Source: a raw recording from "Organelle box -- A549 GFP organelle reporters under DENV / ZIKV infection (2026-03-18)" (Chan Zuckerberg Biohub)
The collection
Live A549 human lung adenocarcinoma cells, each well carrying one GFP-tagged organelle marker, were imaged in 3D every 6 h on a spinning-disk confocal in two uninfected wells, one dengue well and one Zika well. With this marker there are 9 dengue, 9 Zika and 18 control fields.

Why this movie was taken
It is one field of the dengue well (C6), recorded as part of the survey and not chosen for what it shows. Left: GFP-RAB11A, marking recycling endosomes, as a maximum projection that may not span the cells' whole depth (gamma 0.7; the brightest parts can saturate). Right: one plane of label-free phase, reconstructed from brightfield. Scale 0.353 µm per pixel. There are four frames, at 0, 6, 12 and 18 h after the first; filming began a few hours after virus was added, and the dose is not given. No channel reports which cells are infected. Cells can move, divide or detach unseen between frames. Bleaching, drift and focus are uncorrected, and fields of one well are not independent replicates.

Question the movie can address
Do the RAB11A signal, cell shape or cell number change over 18 h in a dengue-exposed well, and how does this compare with control and Zika wells?

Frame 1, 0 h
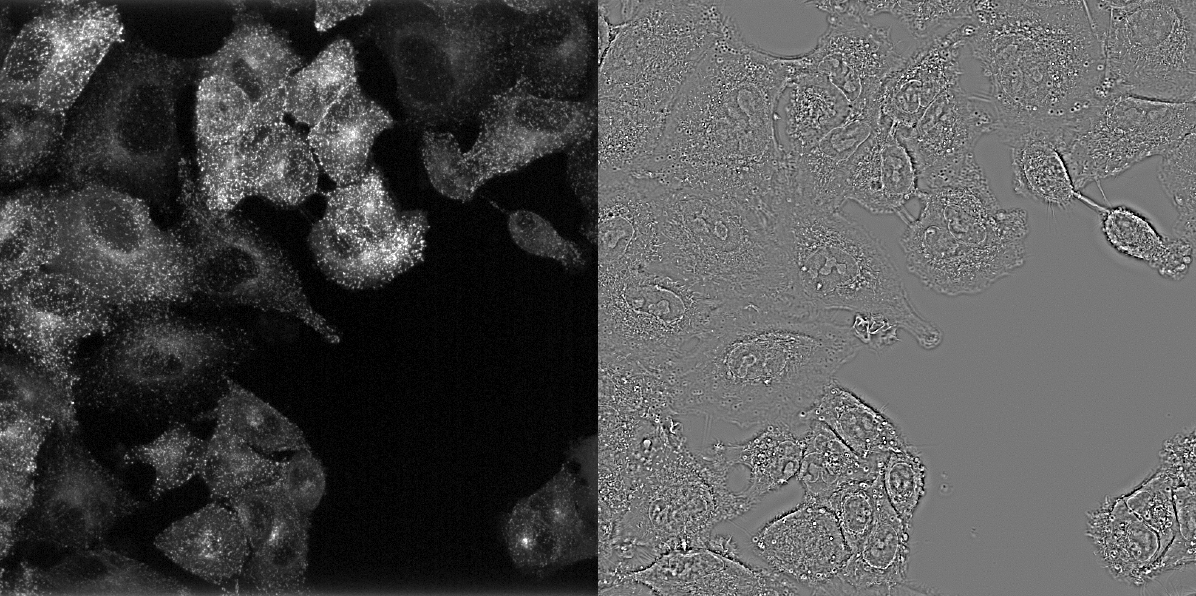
These A549 epithelial cells are continually returning internalised membrane and receptors to their surface, a job in which RAB11A is a central regulator. In its active, GTP-bound form this GTPase sits on recycling endosomes and recruits effectors that link them to microtubule and actin motors. In many cells these carriers gather around the centrosome and also travel outward to the cell edge. Dengue virus enters by endocytosis and replicates on ER membranes, and work on the related West Nile virus implicates recycling endosomes in particle exit. The experiment asks whether this compartment, cell shape or cell number changes after exposure.

At this first time point the recycling system looks intact: GFP-RAB11A marks many separate puncta through the cytoplasm, and some cells also have a brighter cluster beside the nucleus, probably the pericentrosomal pool. One fan-shaped cell carries dense puncta toward its free edge, perhaps supplying membrane or adhesion receptors for spreading. Compact neighbours are much brighter than the broad, flat cells, which could reflect reporter level or cell thickness. Phase shows mostly spread, attached cells bordering open substrate, with a narrow cell tethered to its neighbour by a thin strand. Nothing here identifies infected cells, and since virus was added hours earlier, this is not a pre-infection baseline.

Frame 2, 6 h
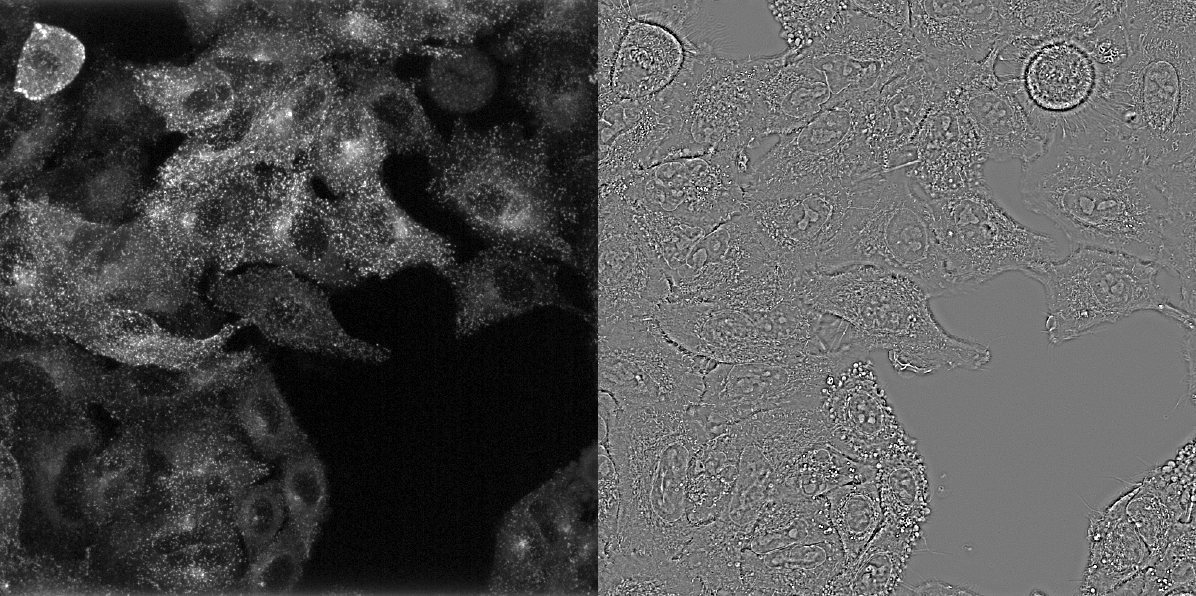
The cells have kept spreading, moving and probably dividing, and their recycling system still looks organised. The compact, bright cluster has given way to flatter cells in a more continuous sheet, which already joins the lower colony along its inner side, and bare substrate has fallen from about a quarter of the field to under a fifth. Six hours is too long to match every cell, so spreading, migration and division cannot be separated here. The flatter cells are about a quarter dimmer than the earlier cluster yet still hold scattered RAB11A puncta and juxtanuclear clusters. This fits cell thickness contributing to the earlier brightness, although bleaching or a different mix of cells could also lower it.

Two cells have now contracted, and both still reach the substrate through radial retraction fibres, as cells do in mitotic rounding, though early detachment is possible. One is nearly spherical, about 24 µm across, with dim, diffuse RAB11A; RAB11 endosomes are known to spread through the cytoplasm in metaphase and anaphase [PMC12395799], but much of so tall a cell may also lie outside the projection. The other is domed, with one straight side, and its strong RAB11A signal is about twice as bright near the edge as at the centre. Neither is evidence of dengue damage, since uninfected A549 cells also round to divide.

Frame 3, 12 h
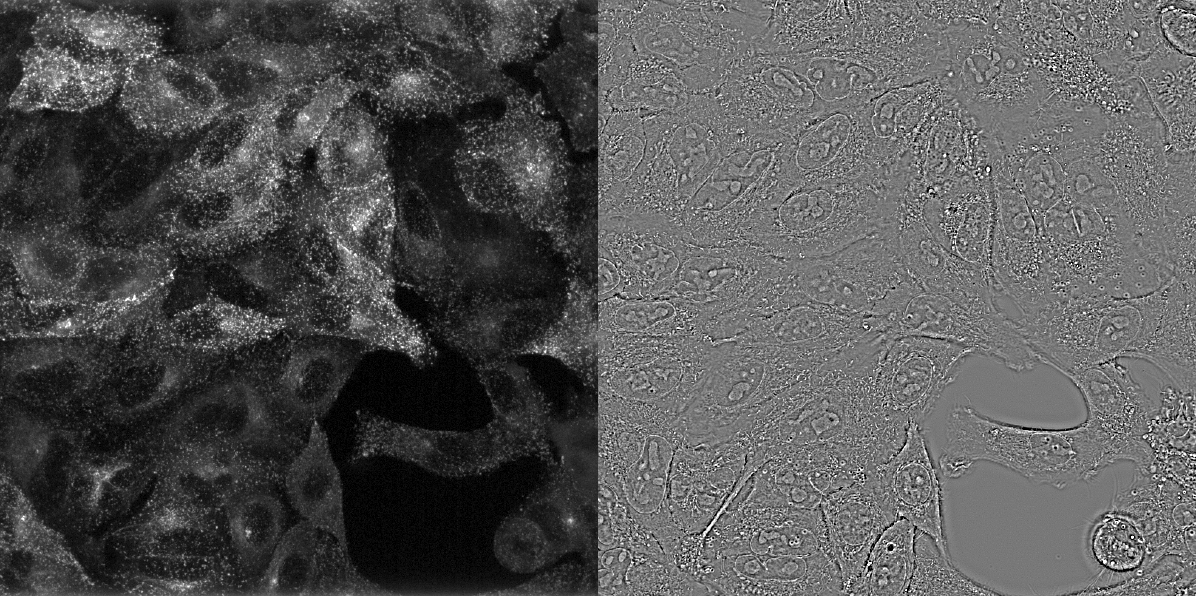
The cells have closed much more of the open substrate, which falls to about 6% of the field: the join between the upper sheet and lower colony has extended outward, leaving a much smaller gap on the right. A549 cells readily spread and migrate into free space. Here one elongated cell reaches across the gap, with RAB11A puncta extending to its blunt tip, where recycling could supply membrane and integrins, though the frames do not show cargo delivery.

The recycling compartment keeps its organisation, with dispersed puncta and juxtanuclear clusters in many cells. In one weakly labelled cell of the lower sheet, RAB11A instead gathers into a branched, star-like figure, perhaps tubular recycling endosomes packed beside the nucleus. Strongly and weakly labelled cells now lie side by side, both flat, so reporter level probably explains more of the brightness difference than thickness alone.

Neither earlier contracted cell remains in place. Bright, spread cells occupy the site of the strongly labelled one, which fits division and respreading, but detachment or replacement went unobserved. A new rounded cell, about 18 µm across with dim RAB11A, sits beside the gap. There is no widespread rounding or loss, but without an infection marker this cannot tell us whether dengue is replicating.

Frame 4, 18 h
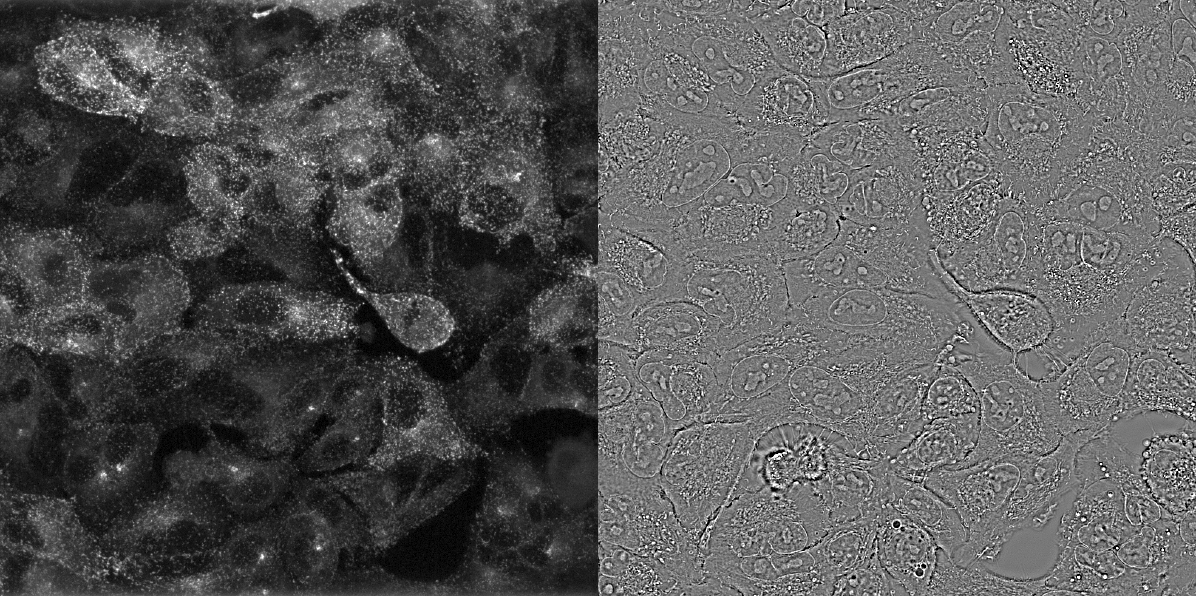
The cells have filled most of the remaining space, leaving only small openings on the right, about 1% of the field. The elongated cell can no longer be picked out, so spreading, migration and division may all have contributed.

Near the former gap, a cell has a compact body and a tail over 20 µm long, lined with RAB11A puncta brighter than most of those in the body. It may be the strongly labelled flat cell seen there before, now contracted. A migrating cell whose rear adhesions release slowly would look like this, with endosomes perhaps confined in the tail, but partial detachment is also possible.

In the lower sheet, one refractile, two-lobed cell has pulled back from its neighbours, leaving retraction fibres across bare substrate. Dim, diffuse RAB11A signal lies over its body, as in the earlier rounded cells, although a cell beneath it could contribute; it may be dividing, dying or partly above the projection. Beside an opening at the field edge, a second rounded cell, bordered by small surface blebs, is also dim and diffuse, so its fate is equally open.

Most cells keep dispersed puncta, and several weakly labelled ones show compact juxtanuclear foci. Over 18 h, then, neither the recycling compartment nor the sheet collapses. Whether subtler changes reflect dengue requires the control and Zika fields and an infection marker.

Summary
A549 cells return internalised membrane and receptors to their surface through recycling endosomes, where active RAB11A recruits effectors linking carriers to motors. Throughout this movie, GFP-RAB11A marks scattered cytoplasmic puncta and, in some cells, a juxtanuclear cluster that is probably pericentrosomal.

At 0 h, compact, strongly labelled cells lie beside flat, dim ones, around bare substrate covering about a quarter of the field. By 6 h the upper cells form a flatter, more continuous sheet joined to the lower colony on its inner side, and two cells have contracted, both with retraction fibres. The spherical one, with dim, diffuse RAB11A, is consistent with mitosis. By 12 h the join has extended, about 6% of the field is bare, and an elongated cell extends into the remaining gap. By 18 h the field is nearly confluent. A compact cell trails a RAB11A-rich tail, and a two-lobed refractile cell and a blebbed round one, both dim and diffuse, are of uncertain fate.

Spreading, migration and division probably all contribute to the closure, but six-hour intervals hide their shares. The recycling system keeps its general organisation while the cells rearrange.

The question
Cell shape, number and coverage clearly change here: cells flatten, bare substrate falls from about 26% to 1%, and a hand count of visible nuclei rises from about 32 to 67, though immigration cannot be separated from division and some nuclei are hard to see. RAB11A puncta persist, at nearly constant density, in all four frames. The bright group of cells at 0 h has spread by 6 h.

Closure is not particular to dengue: two control fields go from about 32% bare to 3–6%, and two Zika fields and a second dengue field from 12–18% to essentially none. Dispersed puncta and juxtanuclear clusters persist in those fields too. Mean RAB11A signal per covered area falls in both control fields (7–27%, depending on how cells are outlined); in the dengue and Zika fields it rises or falls less. With two fields each, one dengue and one Zika well, and different cell densities and reporter levels, that is only a hint. Widespread rounding or loss is absent here. Without an infection marker or pre-infection baseline, neither a dengue effect nor its absence can be inferred.

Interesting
1. Several weakly labelled cells in the lower sheet show compact juxtanuclear RAB11A foci at 18 h. Crowding, cell-cycle stage or infection might gather endosomes at the centrosome. Similar foci exist here at 0 h and in a control field at 18 h, so they are not specific to dengue and confidence in a real increase is low. Test by scoring foci against cell density across all wells, with centrosome and dengue NS3 or double-stranded RNA staining.

2. Bright puncta line the thin tail of the contracted cell at 18 h. The tail may hold endosomes recycling integrins during slow rear release, or simply confine them. The enrichment is clear, its function uncertain. Test with minute-scale imaging of RAB11A and integrin β1, with RAB11A depletion.

3. The two contracted cells at 6 h differ: the sphere is dim and diffuse, while the domed one is about twice as bright near its edge as at its centre. They may be at different mitotic stages, or differ in reporter level or depth within the projection. Confidence is low about cause. Test with full-depth imaging, a DNA dye and a cytosolic reference.

